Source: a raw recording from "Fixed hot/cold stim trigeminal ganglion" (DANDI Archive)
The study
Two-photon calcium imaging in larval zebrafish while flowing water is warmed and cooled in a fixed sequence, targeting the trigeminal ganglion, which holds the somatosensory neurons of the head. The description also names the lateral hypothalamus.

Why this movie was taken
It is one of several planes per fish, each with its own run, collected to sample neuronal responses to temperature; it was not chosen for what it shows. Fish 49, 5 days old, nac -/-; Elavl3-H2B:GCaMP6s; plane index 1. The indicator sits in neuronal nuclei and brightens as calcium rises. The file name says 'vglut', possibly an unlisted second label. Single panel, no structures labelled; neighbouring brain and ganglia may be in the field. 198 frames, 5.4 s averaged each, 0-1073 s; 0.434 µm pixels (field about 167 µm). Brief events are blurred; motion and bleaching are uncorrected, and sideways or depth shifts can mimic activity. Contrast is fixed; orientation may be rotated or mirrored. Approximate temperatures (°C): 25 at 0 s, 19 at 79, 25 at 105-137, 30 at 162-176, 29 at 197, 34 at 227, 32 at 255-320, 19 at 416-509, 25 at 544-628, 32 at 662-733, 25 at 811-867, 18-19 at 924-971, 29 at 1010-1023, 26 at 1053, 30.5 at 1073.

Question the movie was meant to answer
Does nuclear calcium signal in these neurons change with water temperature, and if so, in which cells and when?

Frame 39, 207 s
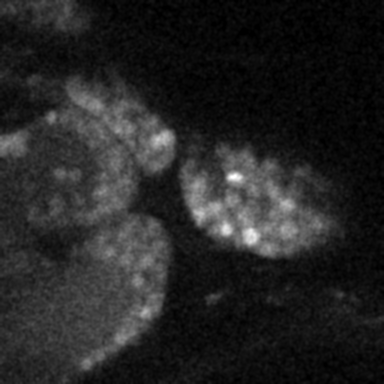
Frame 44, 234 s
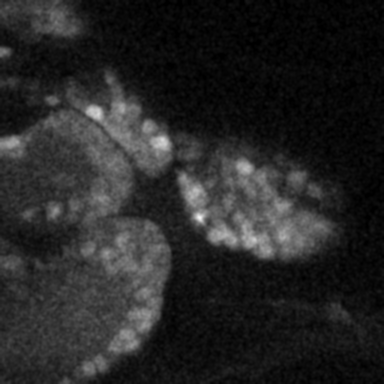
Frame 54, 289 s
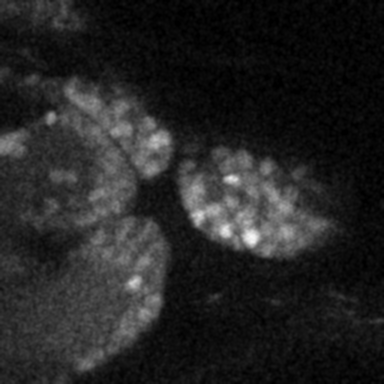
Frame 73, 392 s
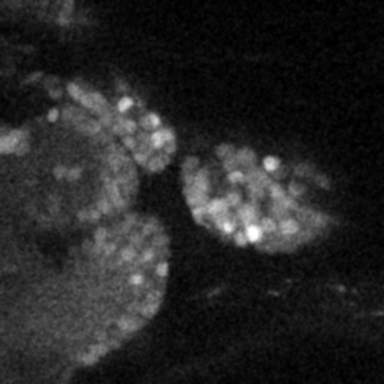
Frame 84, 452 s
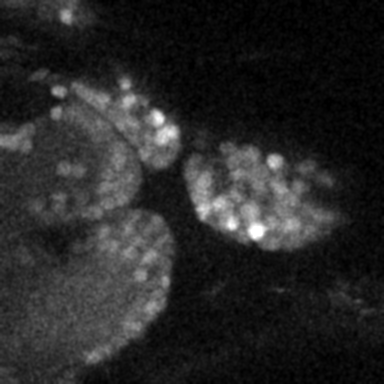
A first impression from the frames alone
One inner ganglion neuron rises repeatedly in warm or warming water, opposite to the outer-edge cold-linked cell. Seen: its nucleus is bright at 153, 207-212, 305-349, 643, 735-763 and 1057-1073 s, and near its neighbours' level in the cold at 425-517 and 828-980 s. The rise at 637-643 s happens while surrounding nuclei keep their places and brightness. Inference: it is probably a warmth-sensitive afferent, so opposite temperature signals coexist in one ganglion within a few cell widths. Heat-gated channels in trigeminal endings are established, but this cell's channel is untested.

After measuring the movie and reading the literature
One head-sensing neuron looks brighter in warm water
In one young zebrafish, a single neuron in the ganglion that senses the head was brighter in water above about 26 °C than in cooler water when the focus matched, but only one of four warmings through 26 °C showed it switching on with the focus fully steady.

The limits come first. Water rose through 26 °C four times. The nucleus brightened at three, but only one crossing, at 631 s, had steady focus throughout. At 147 s focus was still settling, at 1057 s it was returning, and at 1002 s the cell stayed dim as focus began to fail. The brightening at 201-212 s came as focus returned in water already warm. None of five other movies gives a convincing repeat.

What remains is a real effect in one cell. At 631-642 s, as water went from 26.3 to 28.3 °C, the nucleus rose from 1.85 to 3.10 times its surround while the rest of the ganglion barely changed (correlation 0.986), the largest rise in the ganglion (frames). Three rises ending at 23.9-25.4 °C did nothing. In frames with matched focus the ratio is about 1.6-1.7 below 26 °C, 2.5 at 26-31 °C and 2.2 above 31 °C. Each warm frame was compared with a well-matched cool frame at another time: the cell was brighter in 32 of 32 and 21 of 24 in the two long warm periods, and in 1 of 2 and 3 of 3 in the short ones. With focus estimated from other tissue only, its correlation with warm water is 0.68, against 0.45 for the 95% limit of shifted temperature records.

It is a response to level more than to warming. The cell stays bright while water cools from 32 to 28 °C and falls slowly, still raised at 19 °C at 419 s. Averaging 5.4 s per frame blurs brief firing and could make bursts look sustained; it cannot by itself make one nucleus rise while its surround is unchanged. A single plane that moves with temperature can imitate activity, and probably shapes several of the apparent on and off times. The display contrast is fixed and was not the cause.

A cell 16 µm away rises in both long cold periods, so one warm-linked and one strongly cold-linked cell share this ganglion. The conspicuous lower-edge cell mostly follows focus.

I put warmth-related activity of this neuron at about 65%. Warmth detection by its own skin ending, and any channel, are untested; movement or arousal in warm water is not excluded. Warm-excited and cool-driven afferents are established in mice (PMC7272120), and trigeminal warming responses too (PMC12222022). What is new is at most one fish example near 26 °C. A preference for 26-31 °C over hotter water is small and could be adaptation.

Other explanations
1. Depth shift bringing a bright nucleus into view, as main cause: about 15%. For: focus was returning at 2 of 3 positive crossings and at 201-212 s. Against: 631-642 s at surround correlation 0.986, 53 of 56 focus twins brighter in the two long warm periods, and focus alone explaining 17%.
2. Movement, arousal or touch-related firing that is commoner in warm water: about 18%. For: groups of cells flash together, almost only in hot water in fish 45 and at all temperatures in fish 48; two nearby cells here flash in bursts, mostly in hot water. Against: this cell's elevation is sustained and does not share those burst times. No behaviour record was available, so this is not excluded.
3. Temperature acting directly on the indicator: about 2%. GCaMP generally dims on warming (established knowledge), and most neighbours do not rise.

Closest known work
Nearest opened: PMC7272120 (passages read), mouse forepaw C-fibres, one population excited by warm and another cool-driven and silenced by warm. Same: opposite temperature signs among primary afferents. Differs: mouse, skin-nerve recording.
PMC12222022 (passages read): mouse trigeminal GCaMP imaging; Trpv1-expressing neurons reliably detect warming. Same: trigeminal cells answering warmth in vivo. Differs: mouse, cheek, mainly noxious heat.
PMC5912907 (passages read): larval zebrafish trigeminal calcium imaging with irritant chemicals, plus heat-driven locomotion; no single-cell temperature tuning in the passages read. It cites Gau 2013 (zebrafish TRPV1), not opened.
PMC12151342 (searched for 'trigeminal', no match).
PMC6078859, tried from memory, is not in the open collection; heat-ON and heat-OFF trigeminal cells in larval zebrafish are recalled, a lead only.
Left as new: at most one example in a fish, at a mild threshold near 26 °C.

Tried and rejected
- Response to warming itself: not supported; focus-matched correlation with rate of change was -0.22 (printed).
- Purely focal cause: rejected for 631-642 s; not excluded for 1056 s or 201-212 s.
- A first scan of all movies failed its control: it missed this cell in the main movie (0.36, null 95% limit 0.43), because the cell had been included in the focus estimate. Its values, including apparent hits in fish 48 and 45, were discarded. The corrected scan recovers the cell.
- Plane 2 crescent-shaped nucleus, bright in hot frames: rejected by the corrected scan at y180, x248 (0.17).
- Plane 0 cell y205, x253: active only around 215-330 s, not in the second hot period.
- Lower-edge bright cell as cold partner: tracks focus.
- Could not be run: same-cell test across planes (no depth stack), raw-rate onset timing, movement record, channel tests.

